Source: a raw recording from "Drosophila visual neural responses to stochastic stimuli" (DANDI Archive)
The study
The authors changed ion channel expression in single cell types of the fly motion-detection circuit and asked how the timing of their signals relates to the speed tuning of motion detection. Mi1 neurons are excitatory inputs to the direction-selective T4 cells.

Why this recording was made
It is one of a set of voltage recordings from Mi1, in control flies and in flies expressing the bacterial sodium channel NaChBac in Mi1. This female is a NaChBac fly. Two-photon imaging (930 nm) of the optic lobe of a living fly; one grey panel shows ArcLight fluorescence in Mi1, which dims slightly on depolarisation. Visual stimuli were used in the session, but what was shown during this clip, and when, is not stored. The clip is an excerpt (raw frames 799-1578 of 8498), four frames averaged into one, about 0.31 s apart, 0 to 59.69 s, assuming 13 Hz (the series header says 3 Hz). Averaging and 1 px smoothing limit fast detail; voltage signals may be too small to see. Frames appear already motion-corrected, so black margins and jumps may occur; stripes or uniform flicker are probably stray stimulus light. Contrast is fixed within this movie only; bleaching is uncorrected. Scale and orientation unknown; the bands are not labelled.

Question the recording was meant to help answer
How does the Mi1 voltage signal behave over time during visual stimulation when NaChBac is expressed, compared with control flies?

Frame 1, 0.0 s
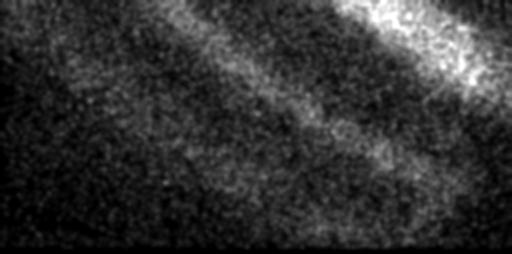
Mi1 neurons form a repeating array in the medulla, about one per visual column, each running through the layers as a thin neurite with tufts of arbor at set depths. From other work, light increments hyperpolarise L1, whose glutamate inhibits Mi1, so Mi1 is released and depolarises; GABAergic inhibition also shapes this ON response [PMC6845231]. Its graded signal then drives acetylcholine release onto T4 dendrites in layer M10, where it is combined with inputs of different timing to compute motion direction. NaChBac adds a voltage-gated sodium conductance that activates at depolarised potentials and inactivates slowly. It could therefore amplify Mi1 responses, reshape their time course or even produce regenerative events, which is what ArcLight is here to test.

The arbors of many neighbouring Mi1 cells merge into three roughly parallel bands, one strong, one intermediate and one faint and diffuse. Mi1 has dendrites in M1 and M5 and output terminals in M9-10 [PMC5991427], so the band in the middle is probably M5; which outer band is M1 and which M9-10 cannot be told without orientation. A neurite-like process already crosses from the end of the intermediate band to the faint band, at the array's edge. Faint strands leaving the strongest band may be columnar neurites, but noise makes this uncertain. Differences between bands probably reflect membrane density, expression and focal depth more than voltage. A single frame gives no baseline, so whether Mi1 is resting or depolarised is unknown; any response should appear as a slight, transient dimming.

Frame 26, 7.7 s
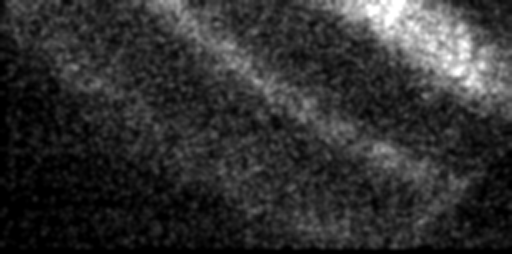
The Mi1 population shows no transient voltage change that stands out over these 8 s. The three arbor bands keep nearly the same ArcLight brightness, ending 0-3% below their starting level, and the shifting bright spots within the strongest band are no larger than frame-to-frame noise. No large dimming shared across the layers, as a strong synchronous depolarisation might give, is evident. That does not mean the cells are silent: Mi1 signals are graded, ArcLight changes are typically only a few percent, and neighbouring columns responding at different times would partly cancel in a merged band. A steady NaChBac-driven depolarisation would also go unseen without a resting baseline.

Averaging these frames brings out the columnar neurites: thin, roughly parallel strands cross both gaps between the bands, spaced along the array as one Mi1 per column would predict. The strands I noted at the strongest band are therefore real. The process at the array's edge runs the same way, but is several times brighter and about twice as broad, so it may be a small bundle of Mi1 neurites. It is sharper in some frames than others, no more than photon noise would make it.

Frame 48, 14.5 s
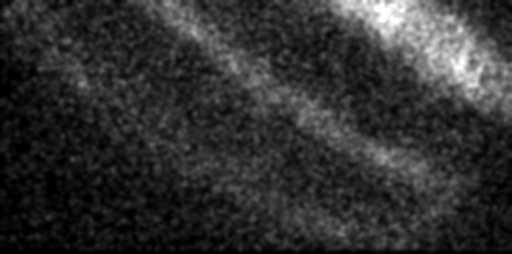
The Mi1 population dims slightly in all three layers: by 10-14.5 s ArcLight in each arbor band is about 4-5% below its level in the first 4 s. A shared loss like this could come from bleaching or from slow depolarisation of the whole population. Bleaching is the simpler reading, because the loss is similar in every layer and does not recover, but brightness alone cannot separate the two. No brief dimming stands out on top of it. In other cells NaChBac commonly produces plateau depolarisations longer than 100 ms [PMC12487611], so large regenerative events shared by many columns might have dimmed several bands and then recovered; none is evident. Smaller, briefer or unsynchronised events remain possible, and without resting or control data this says nothing yet about how NaChBac alters Mi1.

The process near the array's edge stays in place throughout, and so do the thin strands in the gap between the two brighter bands when the frames are averaged, although single frames show them poorly. Both are stable anatomy, as Mi1 neurites crossing the layers should be.

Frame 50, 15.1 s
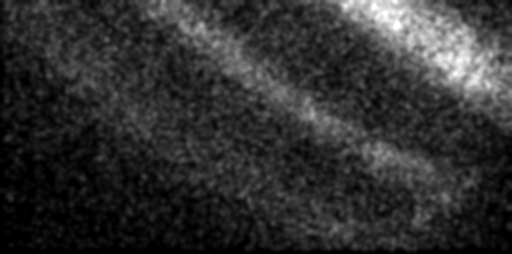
The Mi1 population shows no voltage change I can separate from noise over this 0.6 s. The two brighter arbor bands are about 4% and 8% above their trend at 15.1 s, which as voltage would mean hyperpolarisation, but the faint band does not follow and the rise lasts one frame. Bright patches in the strongest band rearrange without a lasting dimming. Mi1 responses in other work unfold over tens to hundreds of milliseconds, so a response could begin and end within two or three of these averaged frames. A few-percent ArcLight change that brief would be lost here unless many columns were averaged over repeated stimuli.

The process joining the intermediate and faint bands looks broad at 14.5 s, thin and slanted at 14.8 s, then beaded at 15.1 s. Neurites do not remodel that fast, and photon noise alone makes a process this dim look that variable. Single-frame breadth therefore says little about whether one or several Mi1 neurites run here.

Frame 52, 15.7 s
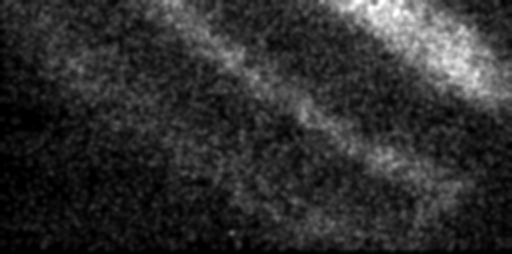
The Mi1 population dips together for one frame: at 15.7 s ArcLight is about 4, 7 and 4% below trend in the strong, intermediate and faint bands. At 15.4 s only the strongest band was low, by 4%. Dimming across all the layers is the pattern a depolarisation spreading through Mi1 would give, but single-frame coincidences of this size are expected from noise a few times a minute, so I do not count it as a response. Losing a few bright spots in the strongest band is also what photon noise would do.

The edge of the strongest band facing the intermediate band shows no withdrawal, so nothing here suggests that its arbors moved or left focus.

The process joining the intermediate and faint bands is weak at 15.4 s and broad and diffuse again at 15.7 s, within noise for so dim a neurite or small bundle.

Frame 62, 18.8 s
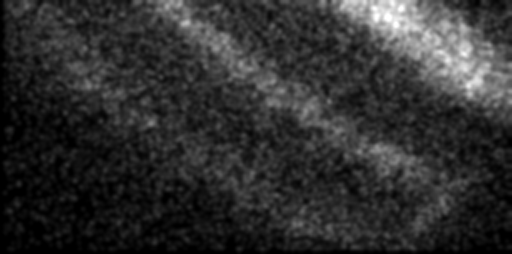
The Mi1 population shows no transient voltage change I can separate from noise over these 3 s, but its baseline keeps sinking. The strongest arbor band recovers for one frame at 16.0 s, then averages about 5% below its 10-14.5 s level through 18.8 s; the intermediate band is about 3-4% lower and the faint band unchanged. Bright patches in the strongest band persist, so the dimming does not come from losing the structure. Continued bleaching is the likeliest cause. A slow depolarisation confined to the two brighter layers is not excluded, though nothing marks its onset in all three.

The process joining the intermediate and faint bands looks thin and straight at 17.8 and 18.8 s but more diffuse at 17.2 and 18.2 s. It keeps the same place in the array, so it is probably a stable Mi1 neurite or small bundle seen through photon noise.

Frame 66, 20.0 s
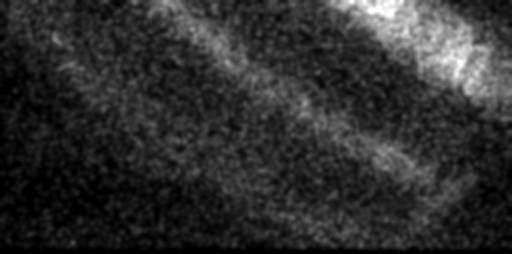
The Mi1 population shows no transient voltage change I can separate from noise, and the same arbors stay in view. The strongest band looks lobed at 19.7 s and divided into uneven blocks with a notched inner edge by 20.0 s. The main lobes along its inner edge sit where they sat in earlier frames, so they are standing structure that this frame happens to show well. Each Mi1 neuron arborises largely within its own visual column, so these lobes may be tufts of one or a few neighbouring cells. Misaligned frames averaged together could sharpen the steps between them, so I would not count columns from them. No dimming is shared between the layers.

At 19.4 s faint strands cross the gap between the two brighter bands. They lie along the same lines as the strands in earlier averages, so they are probably Mi1 neurites even though they are mostly lost in noise by 20.0 s. The process near the array's edge persists.

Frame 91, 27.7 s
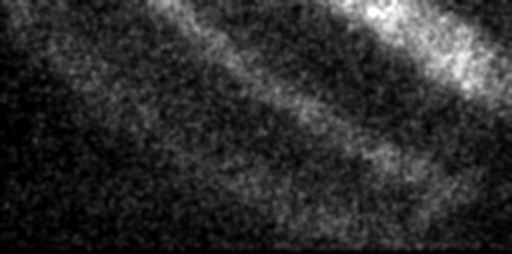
The Mi1 population shows no transient voltage change I can separate from noise over these 8 s, while all three layers go on dimming slowly. By 27.7 s ArcLight is about 8-13% below its starting level in each arbor band, with the intermediate and faint bands losing about 4% in this interval alone. The loss is gradual and leaves the pattern within each band unchanged, which fits bleaching better than arbors leaving focus. A slow population depolarisation, as a persistent NaChBac current might produce, would also dim every layer and cannot be separated from bleaching here.

The sharp blocks and notches in the strongest band soften in single frames by 22.5 s, but averaging shows the same lobes still in place. They are therefore stable differences in Mi1 arbor density, expression or focus, and columnar tufts remain possible.

Fine speckle keeps changing over them, as photon noise should. The process near the array's edge also persists, as do the thinner strands in both gaps.

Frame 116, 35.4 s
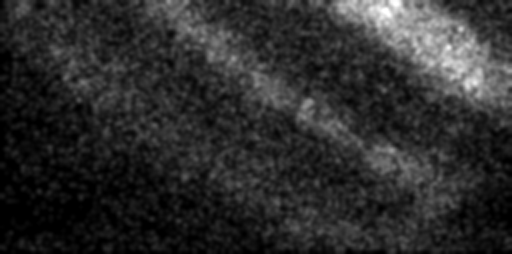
The Mi1 population shows no transient voltage change I can separate from noise over these 8 s, but the shared loss of ArcLight signal continues. By 35.4 s all three arbor bands are about 11-14% below their starting brightness. Bleaching explains this most simply, since the loss is similar in every layer; a slow depolarisation could contribute without being recognisable. On top of this trend the strongest band looks a little duller at 28.9 s, brighter at 31.4 s and softer again by 34.2-35.4 s, but the other bands do not follow in step. A response much shorter than these changes, or limited to some columns, would be lost.

The intermediate band is nearly continuous through 34.2 s, then shows clumps with a narrow stretch between them at 35.4 s. The clumps lie on two dense spots that the band keeps in averages throughout, so they are probably real Mi1 arbor, standing out when noise thins the stretch between them.

The denser region of the strongest band stays in place, supporting stable arbor or expression differences. The process near the array's edge also persists.

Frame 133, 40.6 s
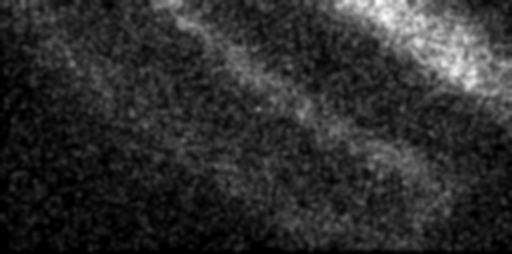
The Mi1 population dips in all three layers at 38.2-38.5 s: ArcLight falls about 2-3% below trend in the strong band, 3-7% in the intermediate and 1-6% in the faint, and is back by 38.8 s. In sign and in reaching every layer, this is what a depolarisation of about half a second would give. It is no larger than the deepest dip noise alone should produce in a minute, and stimulus times are unknown, so it is at most a candidate. No dimming lasts for seconds beyond the slow trend, which argues against NaChBac holding many columns depolarised after a response.

The clumps in the intermediate band are less obvious from 36.3 s, but averaging keeps its two dense spots in the same places. They are stable Mi1 arbor whose contrast varies with noise from frame to frame.

The process near the array's edge is thin between 36.3 and 39.7 s, meeting the intermediate band at a steep angle, and diffuse by 40.6 s. Its constant place fits a stable Mi1 neurite or small bundle.

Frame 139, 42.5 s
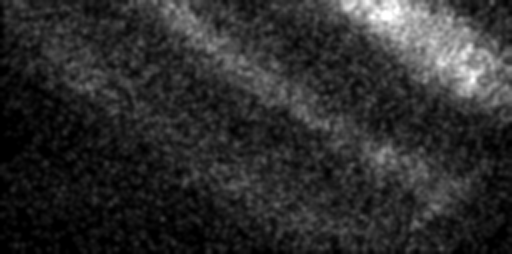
The Mi1 population shows no voltage change I can separate from noise over these 2 s. At 41.8 s all three arbor bands are low for one frame, by about 3, 6 and 3%, but they do not recover together: the strongest band stays low until 42.2 s while the faint band is already above trend. These frames are consecutive, so a large NaChBac-prolonged depolarisation lasting half a second or more should span at least two of them in every layer. None does, which argues only against a large response shared by many columns.

The intermediate band breaks into segments at 41.2 s and is nearly continuous again by 41.8 s. The segments fall on the same two dense spots as at 35.4 s, so they are probably standing Mi1 arbor; only their visibility changes this fast, as noise would make it.

The process near the array's edge is a thin slanted line at 40.9 s, blurs, then is thin and slanted again by 42.5 s. Its return at the same place and angle fits a stable Mi1 neurite or small bundle.

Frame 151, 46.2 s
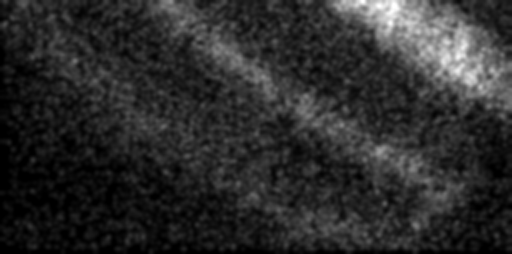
The Mi1 population shows no voltage change I can separate from noise over these 4 s. At 43.7 s ArcLight dips about 1% below trend in the strongest arbor band and 4% in the intermediate one, and both are above trend at 44.0 s, but the faint band is high at both times, so this is not a dimming shared by every layer. A large NaChBac-driven plateau lasting a second or more and shared by many columns should have spanned several frames; none stands out, though a few-percent change could still be missed. All three bands are now 10-17% dimmer than at the start, probably through bleaching.

One bright spot near the inner edge of the strongest band stays in nearly the same place from 42.5 to 46.2 s while finer speckle around it changes. It is therefore probably real structure, such as a dense Mi1 tuft or well-labelled membrane in focus.

The intermediate band narrows midway along at 46.2 s, beside one of its two standing dense spots, so uneven Mi1 arbor and noise could explain this without any change in the cells.

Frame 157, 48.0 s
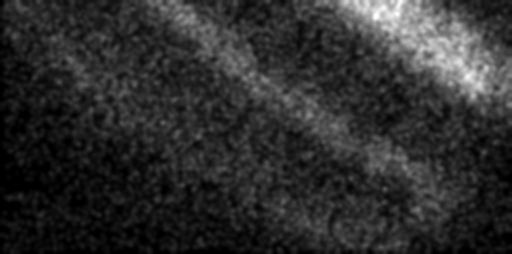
The Mi1 population shows no voltage change I can separate from noise over these 2 s of consecutive frames. From 46.5 to 46.8 s ArcLight rises by about 5-7% in all three arbor bands, from roughly 3% below trend to 2-4% above it, as spots in the strongest band flare. As voltage this would be a repolarisation or hyperpolarisation shared by the layers, but it lasts one frame: by 47.1 s the intermediate and faint bands are back at or below trend. Noise gives a few such coincidences a minute, so I do not read it as a response. No dimming spans several frames across the layers, so a large, shared NaChBac-prolonged depolarisation is again not evident; smaller or unsynchronised responses could still be hidden.

The bright spot near the inner edge of the strongest band stays in nearly the same place through 48.0 s, which strengthens the case for a dense Mi1 tuft or well-labelled membrane there.

The process near the array's edge is thin and slanted at 47.4 s and diffuse by 48.0 s, when it is also unusually dim; photon noise is enough to explain both.

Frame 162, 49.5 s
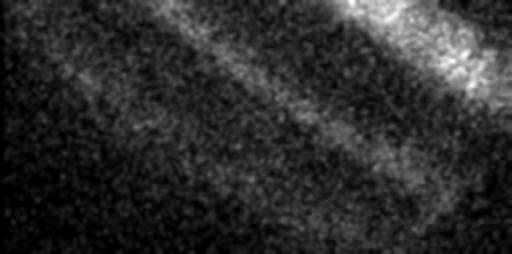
The Mi1 population shows no voltage change I can separate from noise over these 1.5 s of consecutive frames. The densest part of the strongest arbor band is soft at 48.3 s, then holds several bright spots from 48.6 to 49.5 s. If this were voltage, brighter ArcLight would mean repolarisation or hyperpolarisation, but the spots differ from frame to frame, the band as a whole does not brighten, and the other two layers do not brighten in step, so photon noise over a dense arbor is likelier. A response confined to a few columns or one layer is not excluded.

The bright spot near that band's inner edge is sharpest at 48.9 s and weaker at 49.2 s, but keeps roughly the same place, again suggesting a dense Mi1 tuft or well-labelled membrane.

The process near the array's edge is broad at 49.2 s and a thin, slanted line by 49.5 s, too fast for remodelling and within what noise does to a stable neurite or small bundle this dim.

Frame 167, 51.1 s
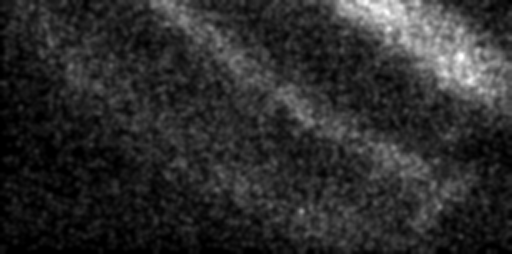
The Mi1 population shows no voltage change I can separate from noise over these 1.6 s of consecutive frames. At 49.8 s ArcLight is about 1-3% below trend in all three arbor bands, and at 50.2 s about 1-3% above it, as the densest part of the strongest band regains contrast. A small shared depolarisation ending then would look like this, but so would noise. A large NaChBac-prolonged depolarisation shared by many columns is again not evident, while a small or local one could be missed.

The bright spot near that band's inner edge keeps its place, sharpest at 50.5-50.8 s. By 51.1 s a spot deeper in the band outshines it, probably through noise, so I still read the first as a dense Mi1 tuft or well-labelled membrane.

The process near the array's edge is thin at 49.5 s and broad by 51.1 s, when it seems to extend slightly past the intermediate band toward the strongest one. A faint strand lies on that line in averages from the start of the movie, so the extension is probably real and fits a Mi1 neurite spanning the layers.

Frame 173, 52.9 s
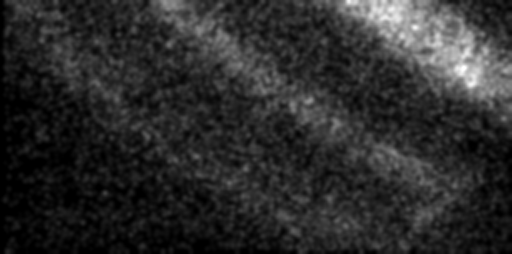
The Mi1 population shows no voltage change I can separate from noise over these 1.8 s of consecutive frames. The strongest arbor band looks more even at 51.7 s, yet its total ArcLight signal is then about 3% above trend, and it is about 3% below trend at 52.0 s when bright spots return. Evenness is therefore not dimming in this band, and should not be read as depolarisation. The other two layers show no dip shared with it, so a large, shared NaChBac-prolonged depolarisation is again not evident.

The bright spot near that band's inner edge outshines its surroundings at 52.0 s, breaks into slanted streaks at 52.3 s and is compact again by 52.9 s. Mi1 membrane could not rearrange and recover that fast. The wider pattern of the band is intact through these frames, so the streaks are probably noise, and the spot's return supports a dense tuft or well-labelled membrane.

The process near the array's edge stays mostly diffuse, clearer at 52.3 and 52.9 s. Its faint extension toward the strongest band is hard to see in single frames but remains when they are averaged.

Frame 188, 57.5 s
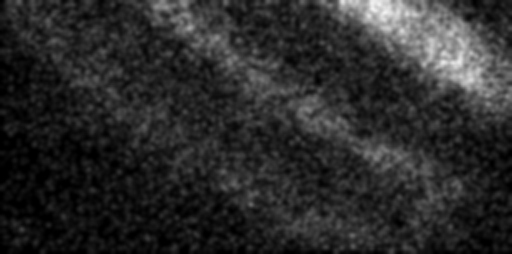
The Mi1 population shows no voltage change I can separate from noise over these 4.6 s. The strongest arbor band looks more even at 54.5 s without dimming, about 1% above trend. At 57.5 s it and the other two layers are all 1-4% below trend, too little to separate from noise. A large NaChBac-prolonged depolarisation shared by many columns is again not evident, although brief or few-percent responses could be missed. The slow loss of ArcLight signal continues in every layer, reaching 12-20% since the start.

The bright spot near the strongest band's inner edge streaks at 53.5 s, is lost in its surroundings at 54.5 s and stands out at 55.4 s. Averaged over these frames it is still in the same place, so a dense Mi1 tuft or well-labelled membrane remains the better reading than chance noise.

The intermediate band is nearly continuous until 56.6 s, then shows clumps at 57.5 s, as at 35.4 and 41.2 s. One dense spot is in the same place each time, as stable Mi1 arbor would be. The process near the array's edge stays in place, thin at 56.6 s and diffuse by 57.5 s.

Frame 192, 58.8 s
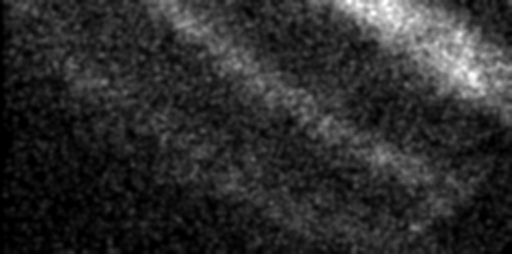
The Mi1 population shows no voltage change I can separate from noise over these 1.3 s of consecutive frames. At 58.5 s ArcLight is about 2-5% below trend in all three arbor bands, and at 58.8 s all three are slightly above it, as the strongest band brightens near its inner edge. The other layers do move with it here, as a brief shared depolarisation would require, but a one-frame coincidence of this size is expected from noise a few times a minute. A large NaChBac-prolonged depolarisation shared by many columns is again not evident. After nearly a minute, the limit is clear: without stimulus times to average over, or a control fly, few-percent graded responses remain untested.

The local brightening is compact at 58.2 s, V-shaped at 58.5 s and compact again by 58.8 s. It lies at the bright spot seen throughout, which supports a stable dense Mi1 tuft or well-labelled membrane under changing noise.

The intermediate band looks continuous again from 57.8 s, though averaging keeps its dense spots. The process near the array's edge is thin and slanted at 57.8 s, then more diffuse, within noise for a stable neurite or small bundle.

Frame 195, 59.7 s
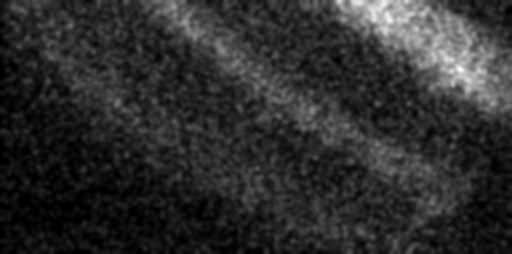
The Mi1 population ends the clip clearly dimmer than it began: ArcLight has fallen by about 17% in the strong band, 20% in the intermediate and 14% in the faint, steeply at first and then more slowly. A gradual loss in every layer, with the arbor pattern unchanged, is most simply bleaching, but a slow depolarisation within it cannot be excluded. No brief response stands out from noise in these last frames. The local brightening near the inner edge of the strongest band breaks into several spots by 59.4 s, but the dense spot there has kept its place all minute, so it is stable Mi1 structure. The faint band rises about 11% from 59.4 to 59.7 s; the other layers do not brighten with it, so noise in a dim band is likelier than hyperpolarisation.

The process near the array's edge curves from the intermediate band toward the faint one at 59.7 s, in the same place as before, supporting a stable Mi1 neurite or small bundle.

Over the minute, no large transient depolarisation shared across layers stood out: a 5% dip lasting about a second should have. Whether NaChBac amplifies or prolongs Mi1's smaller graded responses remains open: that needs stimulus-aligned averages and control flies.

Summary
Mi1 neurons carry light-increment signals through the medulla. From other work, L1 hyperpolarises to light increments, releasing Mi1 from glutamatergic inhibition, with GABAergic inhibition also contributing [PMC6845231]; Mi1's graded depolarisation then drives acetylcholine release onto T4 dendrites. NaChBac adds a slowly inactivating sodium conductance that could amplify or prolong this signal, and ArcLight should dim if Mi1 depolarises.

Here, many Mi1 arbors merge into three layered bands. The middle one is probably M5; the outer two are M1 and M9-10 in unknown order. The main change is slow: from 0 to 59.7 s ArcLight falls by about 17% in the strong, 20% in the intermediate and 14% in the faint band, fastest early on. The arbor pattern stays the same, so bleaching is likelier than focus drift, though slow depolarisation is not excluded. Around this trend no transient exceeded noise. The deepest shared dip (38.2-38.5 s, about 2-5% on average in each layer) was within chance. The thin strands crossing both gaps, a broader process at the array's edge, dense spots along the intermediate band and a lobed strong band all kept their places, so they are stable anatomy; their flickering in single frames is mostly photon noise.

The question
The movie does not answer it. A transient dimming of about 5% lasting a second and shared by all three layers should have been detected, and none was; dips of 3% would often be missed. That weighs only against large, synchronous NaChBac-driven plateaus in this plane. It does not show that Mi1 was silent: smaller graded responses, brief events, columns responding at different times and a steady or slowly growing depolarisation would all be missed. Stimulus timing is unknown, there is no resting baseline, and this clip contains no control fly, so neither response duration nor any NaChBac effect can be judged. Nor should NaChBac be assumed to excite: in Kenyon cells it lowered excitability [PMC12487611]. Stimulus-aligned averages of the full-rate data in both genotypes are needed.

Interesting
1. Thin, roughly evenly spaced strands cross both gaps, as one Mi1 neurite per column would, while the process at the array's edge is three to five times brighter and about twice as broad. It could be a bundle, a stretch where the plane follows the columns, or an off-target cell. I am sure it is stable anatomy, less sure what it is. A high-resolution stack and sparse single-cell labelling would tell.

2. All three layers lost 14-20% of their ArcLight signal in a minute. Four other clips, two from control and two from NaChBac flies, all taken later in their recordings, changed by about 3% or less. Early bleaching is the likely cause, but a slow depolarisation would look the same. A voltage-independent membrane marker co-expressed in Mi1 would separate them, and would also show whether brightness differences between layers reflect arbor density.

3. One spot near the strong band's inner edge stayed bright all minute while its fine speckle changed. It is stable, so denser arbor, a tuft or higher expression is likely; which one is a guess. If NaChBac expression also varies between columns, responses could differ too. Column-by-column stimulus mapping with NaChBac staining would test this.

